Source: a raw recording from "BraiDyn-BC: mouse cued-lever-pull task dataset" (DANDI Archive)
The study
25 water-restricted, head-fixed mice were trained over 15 sessions to pull a lever with the right forelimb after a tone for water, during wide-field cortical calcium imaging. The same mice were also imaged at rest and, after training, under anaesthesia with sensory stimulation.

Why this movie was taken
It is one of many recordings, made to relate cortex-wide activity to movement and learning; nobody chose it for what it shows. Male VGluT1-Cre::Ai162 mouse VG1-GC#105, 125 days old, awake and satiated, after training day 1; no tones or rewards, lever free. GCaMP6s in excitatory neurons reports population activity, not single cells. Dorsal cortex through intact skull: olfactory bulbs top, visual cortex bottom, left hemisphere left. Left panel: blue-excited fluorescence. Right: blue minus violet dF/F against each pixel's 25th percentile in the clip, -7.8% (black) to +35.5% (white); some blood-flow signal may remain on vessels. Excerpt of 59.4 s, 199 frames, 0.3 s apart, each averaging 9 raw frames. Lever pulls: 0.9, 2.3-2.7, 8.3, 18.4-22.5 (several), 36.0-36.3, 39.8-40.1, 47.7-49.0 (two), 51.3-52.5 (two), 55.0, 57.0, 57.7-57.8 s; licks 18.5-18.7 s. Load-sensor movement was highest at about 0-4, 18-24 and 46-54 s. No scale.

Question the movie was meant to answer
How does activity across the dorsal cortex vary at rest, and does it relate to spontaneous movements and lever pulls?

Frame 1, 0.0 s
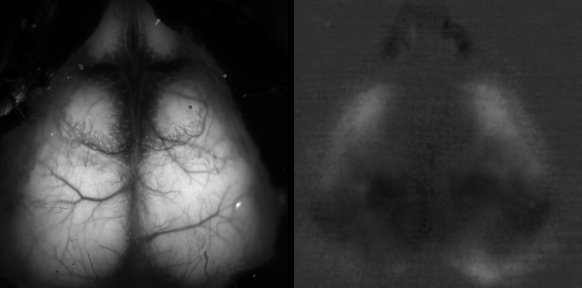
The excitatory neurons of the mouse's dorsal cortex carry GCaMP6s, which brightens when spiking and synaptic input raise their calcium. Through the intact skull, each point pools many cell bodies and a large share of neuropil, so it reports regional activity, smoothed over roughly a second by the indicator's slow decay. Frontal motor areas lie behind the olfactory bulbs, somatosensory cortex lies behind and lateral to them, retrosplenial cortex flanks the midline and visual cortex is at the back. Callosal and thalamic connections usually make the hemispheres rise and fall together, and in other mice movement and arousal drive much of this shared activity. With no tones or rewards and the lever free, the recording asks how much of the variation accompanies self-initiated behaviour.

The cortex starts in a patchy, moderately active state. Frontolateral cortex is raised on both sides, probably including orofacial and anterolateral motor territory, while parietal and medial somatosensory regions sit slightly below their own low baseline. Posterior right visual cortex is active without an equal left partner. The load sensor is already high and a pull follows at 0.9 s, so the frontal signal may reflect ongoing movement or preparation; one frame cannot separate them.

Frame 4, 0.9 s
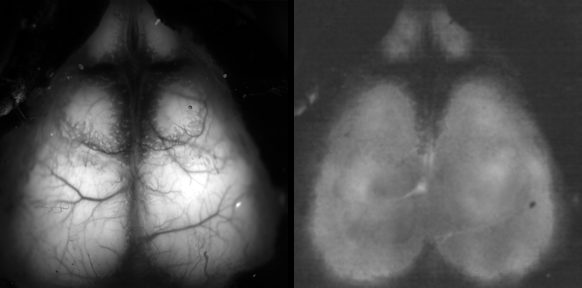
Excitatory neurons across nearly the whole dorsal cortex are recruited in under a second, in a movement-associated, arousal-like state change. The rise starts frontolaterally, fills frontal and lateral cortex by 0.6 s and reaches parietal and medial somatosensory cortex last; those areas are still slightly below baseline at 0.3 s. By 0.9 s both hemispheres and the olfactory bulbs are well above baseline, with the strongest patches, about 20%, in lateral somatosensory cortex on both sides, probably limb or whisker territory. The initial right visual excess is absorbed.

The spread begins before the pull registers but while body movement is already high, so it cannot be assigned to the pull alone. Thalamocortical drive and neuromodulators probably contribute: in other mice, cholinergic and noradrenergic axons brighten at the onset of even small facial movements, with broad synchrony across the dorsal cortex [PMC10238096]. Midline veins also brighten at 0.9 s, probably a brief vascular change, but it stays on the vessels; the ordered regional spread, equally large before blood-flow correction, favours a mainly neuronal rise.

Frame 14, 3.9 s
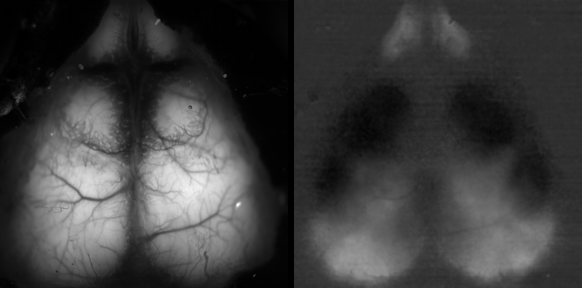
The cortex-wide activation turns into a front-back opposition: excitatory neurons in somatosensory, parietal and visual cortex stay engaged while frontal motor and far-lateral cortex sink to or below baseline. By 1.5 s activity concentrates in bilateral somatosensory patches, probably limb and trunk territory. Visual cortex then strengthens to about 3.0 s, reaching nearly 30% on the left. By 3.9 s the somatosensory patches have largely faded, leaving visual cortex the most active cortical region, and the olfactory bulbs have also dimmed.

The posterior rise precedes the 2.3-2.7 s pull, and the somatosensory patch is stronger on the right, not contralateral to the pulling forelimb. Whole-body movement and arousal therefore probably explain it better than the pull. In other mice, spontaneous walking likewise starts with widespread activation that narrows to a somatosensory maximum [PMC10120783], and running depolarizes limb motor cortex while hyperpolarizing whisker cortex [PMC5883328], so the far-lateral fall may be whisker cortex under inhibition. The frontal decline may reflect withdrawn excitation or local inhibition. Venous brightening vanishes by 1.5 s and returns at 2.4-2.7 s, too quickly for slow blood-volume change and with no detectable lateral brain shift; brief venous emptying or tilt could explain it.

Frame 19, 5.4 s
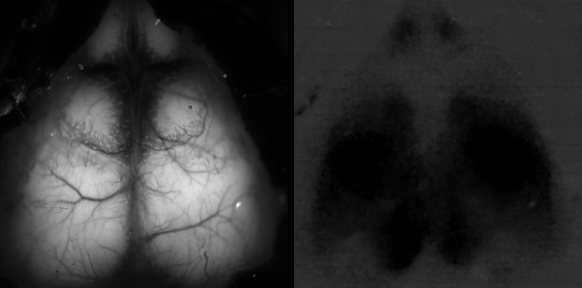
Excitatory neurons across the dorsal cortex drop into a low-activity state as the strong body movement ends at about 4 s, with no pull until 8.3 s. Frontal and lateral cortex reach a deep bilateral trough by 4.5 s, about 8% below baseline, while the posterior activation collapses within about 0.6 s and the olfactory bulbs lose their excess. Loss of movement-related sensory input and arousal drive probably contributes, with indicator decay smoothing the fall. The low signal means relatively little calcium, not absent spiking or proven inhibition.

The low state is not uniform. Frontolateral cortex returns to baseline on both sides for a single frame at 4.8 s while medial frontal cortex stays lower, then sinks again. By 5.4 s the deepest troughs lie in somatosensory cortex on both sides and in retrosplenial or medial visual territory, most on the left, while visual cortex is only just below baseline. So fast a frontal rebound favours changing neuronal drive over slow blood-volume residue, and the trough is nearly as deep before blood-flow correction.

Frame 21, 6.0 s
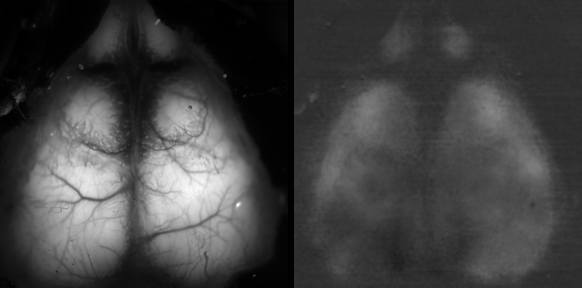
The excitatory neurons leave the low state within 0.6 s, beginning a new bilateral activation more than 2 s before the next pull, while body movement is below its session average. Frontolateral cortex leads on both sides at 5.7 s while the somatosensory troughs are still filling. By 6.0 s activity extends along the lateral margins, and medial somatosensory and parietal cortex sit only slightly above baseline.

This repeats the frontolateral-first order of the opening event, at lower amplitude, so the sequence does not require a pull. Small face or whisker movements, or an internal arousal fluctuation, could drive it; neither is measured here. Posterior right visual cortex again exceeds the left, while left medial visual or retrosplenial cortex remains lowest. The olfactory bulbs recover after frontal cortex, possibly with changed sniffing. This staggered order across regions argues against a uniform optical artefact.

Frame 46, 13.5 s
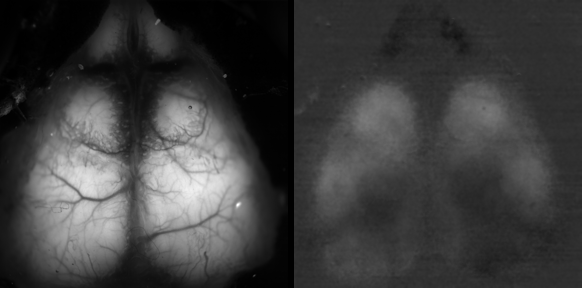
The excitatory neurons repeat the earlier sequence around the pull at 8.3 s, then settle into frontal and lateral activity without another pull. The 6.0 s rise proves abortive: by 7.2 s activity has retracted to frontolateral cortex, while parietal and retrosplenial areas sink. At 8.4 s nearly the whole cortex is active, with bilateral somatosensory patches. By 9.6 s medial frontal and far-lateral cortex are low while parietal and visual cortex stay raised.

This second front-back opposition accompanies a single pull and only average body movement, so it probably reflects a recurring network sequence that modest movement can engage. The sampling cannot show whether the broad recruitment preceded the pull.

Frontolateral cortex recovers from 9.9 s, and by 11.1 s it stands above a moderate somatosensory trough, about 5-6% below baseline at its lowest. Activity then spreads into medial frontal cortex and persists at 13.5 s with lateral patches, possibly orofacial, while the load sensor reports near stillness. Visual cortex now favours the left, so the earlier right bias was transient. The olfactory bulbs fall slightly while frontal cortex rises, arguing against one global signal.

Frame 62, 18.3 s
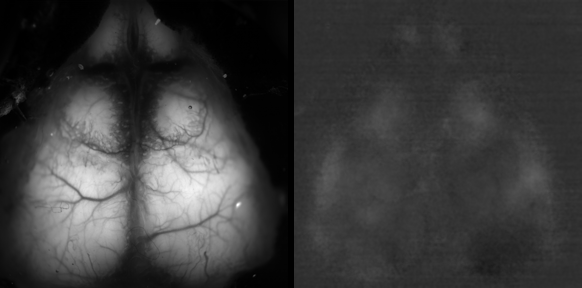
Excitatory neurons build a strong frontal and lateral activation, up to about 16%, with no lever pull and body movement near its minimum, so neither is required to activate this territory. By 14.4 s frontal, lateral and visual cortex are raised on both sides around a much less active somatosensory-parietal zone. Limb somatosensory cortex, prominent in the earlier movement-linked events, thus takes little part, as expected if it needs body feedback. Paired strips beside the midline, probably medial visual or retrosplenial cortex, outlast the broader visual rise to 15.9 s. Medial frontal cortex fades while frontolateral and lateral areas persist, the reverse of the earlier posterior-outlasting sequence. That sequence is therefore not an obligatory ending; unmeasured facial movement or internal state may drive this event.

By 16.8 s the cortex is in another, shallower low state, deepest in right somatosensory cortex. Frontolateral and lateral patches recover by 17.4 s, before visual cortex, and at 18.3 s remain modest, around the time of the 18.4 s pull and 18.5 s licks. This could be orofacial or forelimb preparation, but similar frontolateral-first recoveries occurred without immediate pulls. The olfactory bulbs change by only a few per cent, partly independently, perhaps with sniffing.

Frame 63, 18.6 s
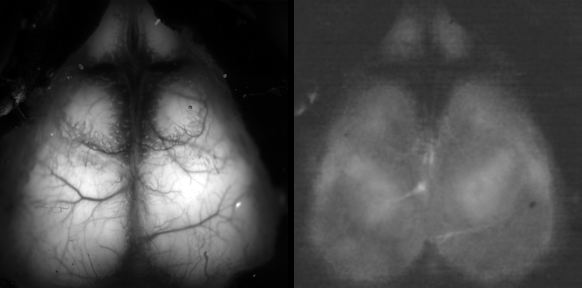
Excitatory neurons across almost the entire dorsal cortex are recruited within one 0.3 s step, as the mouse pulls at 18.4 s, licks from 18.5 s and enters a period of strong body movement. The modest frontolateral and lateral activity at 18.3 s is overtaken by broad, oblique patches in somatosensory cortex on both sides, probably limb and trunk territory, and the posterior right visual trough fills. Limb and body feedback through the thalamus, motor-to-sensory input and an arousal surge could together drive this. The right patch is at least as strong as the left, so right-forelimb feedback alone does not explain it. The olfactory bulbs rise too, perhaps with sniffing.

The rise is too quick for a typical blood-volume response. Midline-draining veins brighten sharply, although the brain shows no measurable lateral shift, so brief venous emptying or a tilt is more likely than sideways motion; the diffuse bilateral patches do not follow vessels and are probably mainly neuronal.

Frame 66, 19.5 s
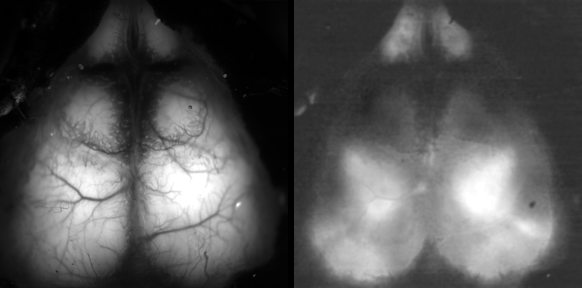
The excitatory neurons turn broad recruitment into a third front-back opposition, the strongest so far, while vigorous movement and repeated pulling continue. Somatosensory patches, probably limb and trunk territory, intensify on both sides at every step, more on the right, which reaches about 35%. Visual cortex joins by 18.9 s, and a posterolateral focus on the right, perhaps lateral visual or auditory cortex, stands out from 19.2 s. Frontal cortex is still raised at 18.9 s but falls quickly, and left frontolateral cortex is near or below baseline by 19.5 s.

Sensory feedback from the moving body and arousal drive probably sustain the posterior rise, with slow indicator decay summing the input. Because movement has not ended, its loss cannot explain the frontal fall; local inhibition or withdrawn excitation could, and the fall appears before blood-flow correction too. The olfactory bulbs strengthen, perhaps with sniffing. The venous brightening vanishes at 18.9 s and partly returns at 19.5 s while the patches grow steadily, so the patches are not a vessel effect.

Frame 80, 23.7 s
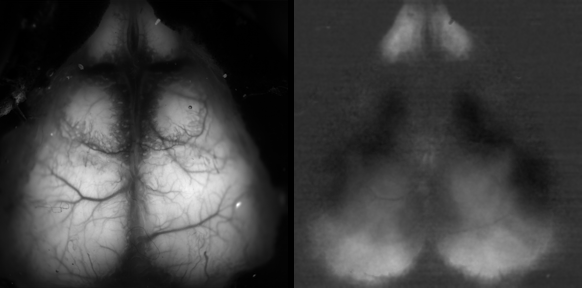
Excitatory neurons hold the front-back opposition for nearly 4 s while pulling continues to 22.5 s, then lose most of it within 0.6 s. The somatosensory patches dip to about 22% on the left and 27% on the right at 20.7 s, regain 27% and 30% around the 21.3-21.5 s pull, and hold near that level to 22.8 s, so they show no progressive adaptation. Visual cortex strengthens to about 21.0 s, most on the left, and then stays there. Continued limb feedback and arousal probably sustain this state. Roughly a third to nearly half of the corrected amplitude comes from the blood-flow correction, as expected if blood volume rises under active cortex, but 14-22% remains without it. Frontolateral cortex stays just below baseline throughout repeated pulls, so its bulk signal does not simply track motor output; far-lateral cortex fades to near baseline, while medial frontal cortex stays slightly raised.

Between 23.1 and 23.7 s, somatosensory cortex collapses on both sides, about a second after the last pull and near the end of strong movement. The synchrony suggests shared drive is withdrawn. Medial frontal cortex sinks while frontolateral cortex remains near baseline. Visual cortex and the olfactory bulbs outlast the collapse, so inputs beyond limb feedback, perhaps lingering arousal and sniffing, probably support them.

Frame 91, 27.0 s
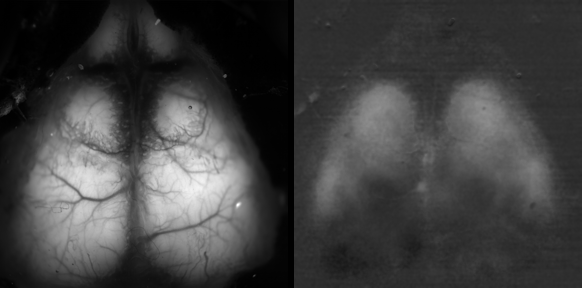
Excitatory neurons reverse the front-back opposition within about 3 s, after strong movement ends and with no pull. Frontal and lateral cortex plunge on both sides by 24.3 s, about 8% below baseline, while visual cortex stays raised. Frontolateral cortex jumps back to baseline first, at 24.6 s, slips slightly, and then frontal cortex as a whole rebounds between 24.9 and 25.2 s, as the trough contracts toward somatosensory cortex. This repeats the post-movement trough and frontolateral-first recovery near 4.5 s, but visual cortex outlasts the trough this time. Post-movement loss of drive probably allows a shared low state, and returning thalamocortical or recurrent excitation ends it.

Frontolateral and lateral activity strengthens to 26.4 s, then extends medially, resembling 13.5 s and again in near stillness. Unmeasured face movement or internal state could sustain it. Visual activity fades, last on the right, and the left dips just below baseline by 27.0 s. The olfactory bulbs fall to about baseline at 25.2 s and stay near it.

A persistent venous signal at the midline probably reflects blood-flow residue, but the abrupt frontal rebound favours neuronal drive.

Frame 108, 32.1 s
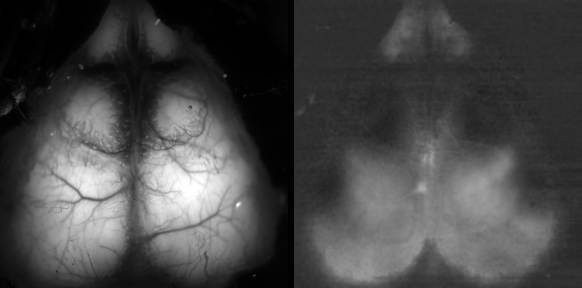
Excitatory neurons swing from frontal-lateral activity into another front-back opposition, with no pull until 36.0 s but with rising body movement. Lateral patches, perhaps orofacial or whisker cortex, peak on both sides near 28 s during near stillness, then fade, while frontolateral cortex weakens and fluctuates and paired strips beside the posterior midline rise by 30.3 s. By 31.2 s frontal and far-lateral cortex are just below baseline while oblique somatosensory patches emerge. By 32.1 s these patches and visual cortex are strongly active on both sides.

The posterior state therefore needs no lever pull. It does fit body movement: the load sensor climbs from below average at 30-32 s to about twice average at 32-34 s, as high as at the start of the recording. Limb and trunk feedback with arousal are again likely sources, although 2 s movement averages cannot show whether the weak rise from 30.9 s came first. The olfactory bulbs climb from 28.8 s, before the broad posterior rise, so a change in sniffing may accompany the same shift in state.

Midline vessels brighten sharply at 32.1 s, probably a vascular or motion effect, but the frontal fall and the patches are already present at 31.2 s, when that signal is faint.

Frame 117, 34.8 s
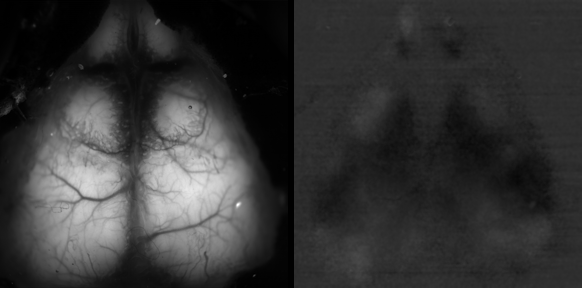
Excitatory neurons end this posterior state in stages as body movement drops from about twice average to below average near 34 s, then enter another low state with no pull until 36.0 s. Somatosensory and posterolateral cortex peak at 32.4 s, most on the right, as frontolateral cortex dips about 3% below baseline. By 33.0 s visual cortex has dropped by more than half while the somatosensory patches persist to 33.6 s, the reverse of 3.9 and 23.7 s, when visual cortex outlasted them. The two regions therefore probably receive partly separate drive, perhaps body feedback and arousal or visual input.

Frontolateral cortex flickers back above baseline at 32.7 and 33.3 s, while the patches are still active, and joins lateral cortex in a weak bilateral rise at 34.2 s as they fade. Unlike near 4.5 and 24.3 s, this handover comes before the general trough. It fails to spread: by 34.8 s medial frontal and lateral somatosensory cortex are moderately low, leaving mainly a left frontolateral remnant. Recurrent excitation may have been too weak to sustain it.

The olfactory bulbs peak near 33.6 s, then collapse, perhaps with sniffing. The midline vessel signal is nearly gone by 33.0 s while the patches remain, supporting a neuronal source for them.

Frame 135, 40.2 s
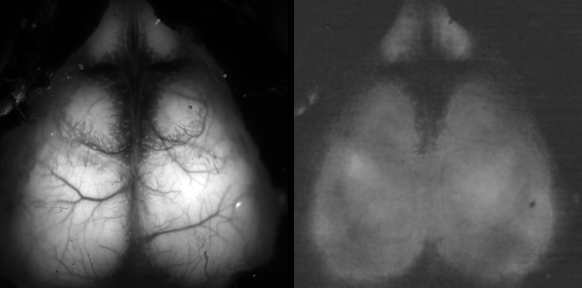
The excitatory neurons show two brief bilateral activations around two pulls, each preceded by frontolateral activity. Frontolateral foci flash at 35.1 s over a broad trough, and by 35.7 s, just before the 36.0 s pull, the cortex has left its low state, with visual cortex and smaller somatosensory foci strongest. At 36.6 s broad somatosensory-parietal patches dominate, perhaps from body feedback, in a period of somewhat raised body movement. Frontolateral cortex stays raised this time, so the front-back opposition is incomplete. By 37.5 s almost everything has collapsed, leaving remnants in the patches and right visual cortex.

Frontolateral cortex restarts first, as paired foci from 37.8 s, and by 39.3 s frontal and lateral cortex are strongly active while visual cortex is below baseline. Recruitment broadens at 39.9 s, during the 39.8-40.1 s pull, and covers nearly the whole cortex by 40.2 s. The frontal lead could be motor preparation, but similar rises have occurred without pulls. A compact left somatosensory focus may include right-forelimb feedback, though the right hemisphere is broadly active too. The olfactory bulbs climb from just below baseline, perhaps with sniffing. The regional order favours a neuronal source.

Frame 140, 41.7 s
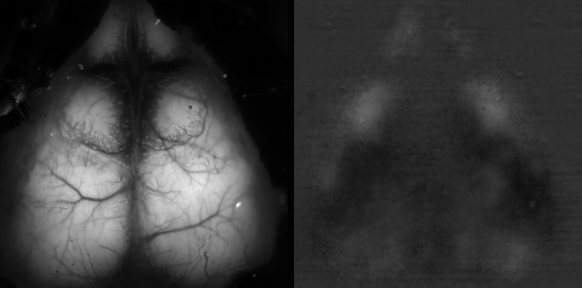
The excitatory neurons run a whole front-back opposition in about 1.5 s after the 39.8-40.1 s pull, the most compressed version so far. Frontal activity drains by 40.5 s as somatosensory patches sharpen on both sides, and visual cortex stays raised. Frontal cortex reaches a deep bilateral trough at 41.1 s, sharply bordered by the fading patches. By 41.4 s the posterior activity has largely collapsed while frontolateral cortex has already rebounded, becoming paired foci at 41.7 s; medial frontal cortex stays low and lateral somatosensory cortex sinks, most on the right.

A single brief pull with moderate body movement, about 1.6 times average over 40-42 s, probably gives only a short pulse of feedback and arousal, whereas repeated pulling and movement above four times average near 20 s accompanied a state lasting nearly 4 s. The one-step frontolateral rebound suggests synchronized excitation returning, perhaps released from inhibition. The frontal trough is, if anything, deeper before blood-flow correction, so that correction does not create it. The olfactory bulbs outlast the frontal collapse, then fade, again partly independent.

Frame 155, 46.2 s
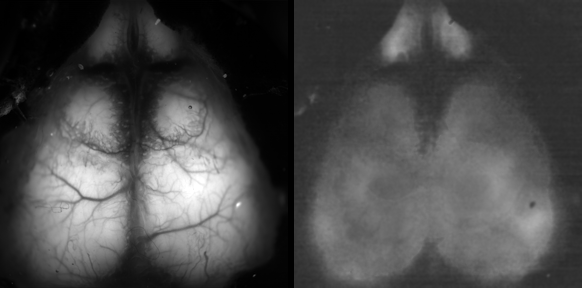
Excitatory neurons go from an abortive frontal-lateral activation into a low state, then recruit almost the whole dorsal cortex between 45.6 and 46.2 s. This surge coincides with the onset of strong body movement but comes about 1.5 s before the 47.7 s pull. Self-motion feedback and arousal therefore probably explain it better than the pull itself, though preparation remains possible.

The 42.6 s frontal and lateral rise largely collapses by 43.2 s, and paired frontolateral foci return only weakly at 43.8 s. A small right somatosensory focus, clearest at 44.1 s, fades slowly through 45.6 s, perhaps from local limb or whisker input, while lateral somatosensory cortex sinks on both sides, deepest on the left. Paired frontal foci reappear at 45.0-45.3 s, drop out for one frame at 45.6 s, and return at 45.9 s as the strongest cortical region while medial somatosensory and visual cortex are only starting to rise. The surge thus keeps the frontal-first order, this time including medial frontal cortex.

The olfactory bulbs rise before the surge, right first at 44.4-44.7 s, perhaps with sniffing as arousal builds. At 46.2 s right posterolateral cortex is strongest, at about 20%; the ordered regional spread favours a largely neuronal surge.

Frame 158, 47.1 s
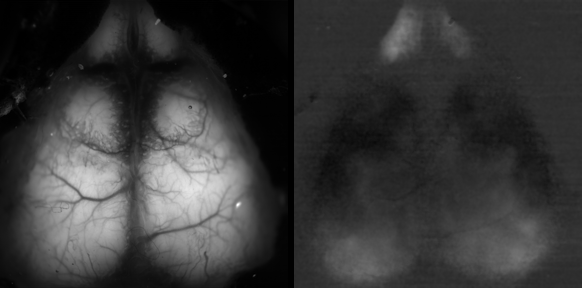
The excitatory neurons turn the cortex-wide surge into a front-back opposition within 0.9 s, before the 47.7 s pull, in a period of strong movement. At 46.5 s frontolateral cortex is already falling while somatosensory patches sharpen on both sides. Paired medial frontal patches fade more slowly, and by 47.1 s frontal and far-lateral cortex form a moderate bilateral trough, about 2-5% below baseline and deeper on the left. The somatosensory patches have nearly gone too, leaving visual and right posterolateral cortex most active.

The low frontal signal 0.6 s before the pull shows that the 46.2 s surge is not motor activity held until the pull. It does not exclude preparation: in mice trained to self-initiate lever pulls, motor cortical activity falls for seconds beforehand [PMC9671502], and a small active population could be hidden in the average. Unlike near 20 s, somatosensory activity does not persist; body movement may be intermittent, or its drive may adapt. Visual cortex probably keeps separate arousal-related or visual input.

The olfactory bulbs outlast frontal cortex, the right fading before the left. The frontal trough is also present before blood-flow correction, so residue does not create it.

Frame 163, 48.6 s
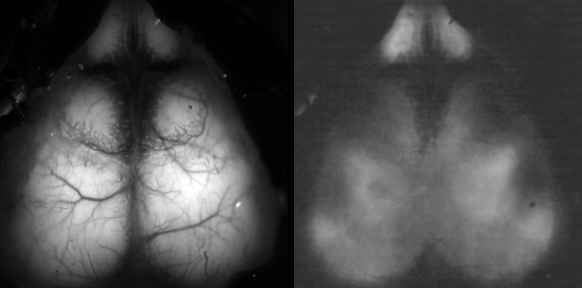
Excitatory neurons rebuild the posterior state as the 47.7 s pull begins, this time starting in somatosensory cortex with no frontolateral lead. After a brief overall fade at 47.4 s, frontal and far-lateral cortex reach a deep bilateral trough at 47.7 s, while only the edges of the somatosensory patches are rising. The patches strengthen on both sides by 48.0 s, and posterolateral foci sharpen by 48.6 s. Limb and body feedback plus arousal probably drive this. The right side is again stronger, so right-forelimb feedback alone cannot explain it.

Medial frontal cortex returns to baseline by 48.0 s and then forms paired raised strips, while frontolateral cortex only climbs back toward baseline. Frontal subregions therefore separate, as near 20 s; the strips, probably secondary motor cortex, may support continued pulling, but they follow pull onset. The left patch's dim centre may separate body-part territories, although a nearby vein fork could contribute. The olfactory bulbs fade to 47.7 s and surge with cortex, perhaps with sniffing.

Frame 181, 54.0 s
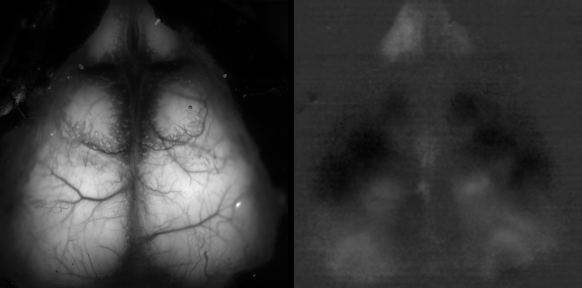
Excitatory neurons hold the posterior state for about 5 s across two pull bouts, with a clear dip between them, then lose it as strong movement ends. Somatosensory, visual and posterolateral cortex peak at about 49.8-50.1 s, roughly a second after the first bout. Within the pull-free gap the patches fall by more than half, from about 27% to 8-10% at 51.0 s. They begin rebuilding by the 51.3 s pull and reach 16-22% by 52.2 s, most on the right. Body movement stays well above average throughout, so movement and arousal probably hold the state above baseline, while each pull bout adds limb feedback or coincides with stronger movement.

Frontolateral cortex is low after each bout, at 49.5-50.7 and 53.1 s, but its low phase is interrupted. It jumps to about 7% above baseline on both sides for one frame at 51.0 s, as the posterior state reaches its minimum and just before pulling restarts, and again at 53.4 s without a pull. Such flashes may be motor drive or briefly released inhibition.

By 54.0 s the patches shrink to small medial remnants, the trough shifts into lateral somatosensory cortex and visual cortex stays weakly raised, resembling the earlier post-movement decline. The right olfactory bulb again fades before the left.

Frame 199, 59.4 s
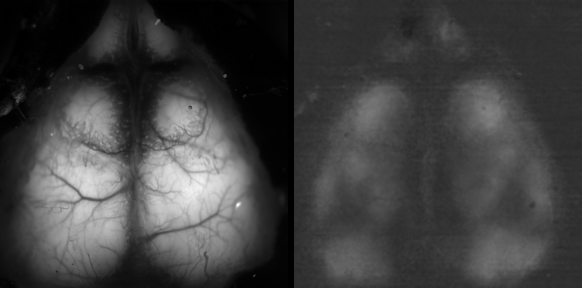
Excitatory neurons leave the post-movement low state and build mixed frontal and somatosensory activity around three brief pulls, without a full front-back opposition. Paired frontolateral foci flash at 54.6 s, before the 55.0 s pull and over persisting somatosensory troughs, dim at 54.9 s, and return from 55.2 s. A compact medial somatosensory focus also grows at 55.2 s, clearly stronger on the left, and leads the right through 57.6 s. This fits right-limb feedback better than earlier right-biased patches, though a nearby vein may sharpen its edge. By 58.5 s the patches are strong on both sides as body movement returns to average, probably through shared body feedback and arousal.

Frontal cortex only dims at 58.5 s; by 59.4 s the patches have faded, leaving frontolateral and visual cortex raised together. The frontal trough is therefore not an obligatory consequence of pulling. The olfactory bulbs switch from left-dominant to right-dominant, perhaps with altered nasal airflow.

Across the recording, somatosensory and visual activity rise and fall with body movement (correlation about 0.9 over 2 s periods), and pulling adds little once movement is accounted for. Frontal-lateral activity, by contrast, is common in near stillness.

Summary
The dorsal cortex's excitatory neurons share thalamic, callosal and neuromodulatory input, so large regions of both hemispheres usually rise and fall together. GCaMP6s reports this as pooled, slowed calcium. Here the cortex moved among a few recurring states. Broad recruitment (0.9, 8.4, 18.6, 40.2, 46.2 s) often gave way to a front-back opposition, with somatosensory, parietal or visual cortex active and frontolateral cortex at or below baseline. This opposition lasted nearly 4 s during repeated pulling near 20 s, about 5 s from 48 s with a dip at 51.0 s, but only about 1.5 s around the 39.8 s pull. Low states often followed (4.5, 24.3, 54.0 s), and frontolateral cortex commonly recovered first (4.8, 24.6, 54.6 s). In near stillness, frontal and lateral cortex could stay active while limb somatosensory cortex took little part (13.5-15, 26-29 s). The order was flexible: at 48.0 s the posterior state rebuilt with no frontolateral lead, and at 59.4 s frontolateral and visual cortex were raised together. Body feedback, arousal and local inhibition probably shape these shifts; none was measured directly.

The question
Largely answered for this minute, as correlation. Resting activity varies strongly, mainly as bilateral regional patterns that change within 0.3 s to several seconds. Averaged over 2 s, somatosensory and visual activity follow body movement closely (correlations about 0.92 and 0.85): both average about 17-18% in periods of at least twice-average movement and 1-2% in quiet ones. The pull-free posterior state at 32.1 s fits too, because movement was about twice average at 32-34 s. Frontolateral cortex was more active in quiet periods (7% against 2%), but that inverse relation was not consistent in other recordings, whereas the somatosensory link held in two other mice and in this mouse later (0.80-0.92). Lever pulls add little once movement is accounted for: frontal cortex is low before the 47.7 s pull and the 55-58 s pulls bring no full opposition. Frontal-lateral activity, as at 14.4 s, needs neither pull nor measured body movement. One minute from one mouse, slow calcium signals, 2 s movement averages and unmeasured face movement prevent causal or precise timing claims.

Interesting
1. Frontolateral cortex often rises before the rest, on both sides (5.7, 24.6, 35.1, 37.8, 45.3 s). It could help restart cortical activity, or receive early orofacial input. The pattern is fairly sure, the cause is not: this region is raised in about half of all frames, so some leads may be chance, and 48.0 s is an exception. Test with faster imaging, face video and bilateral frontolateral silencing.

2. Somatosensory patches were often stronger on the right (3.9, 19.5, 32.4 s), although the right forelimb pulls. Left-limb bracing or whole-body movement could explain this. Confidence is moderate: the right lead averaged only about 2-3%, and was smaller or absent in two later recordings of this mouse, so it is not a large fixed bias, as the left lead at 55.2-57.6 s also shows. Vessels may contribute. Test with tracking of all limbs and sensory mapping.

3. The olfactory bulbs mostly rose with body movement and posterior cortex, but sometimes differed from each other: right first at 44.4-44.7 s, left longer at 47.1 s, then right-dominant by 58-59 s. Sniffing or alternating nasal airflow could drive this. Confidence is low because the differences are small. Test with airflow sensors in each nostril and a calcium-insensitive fluorophore control.

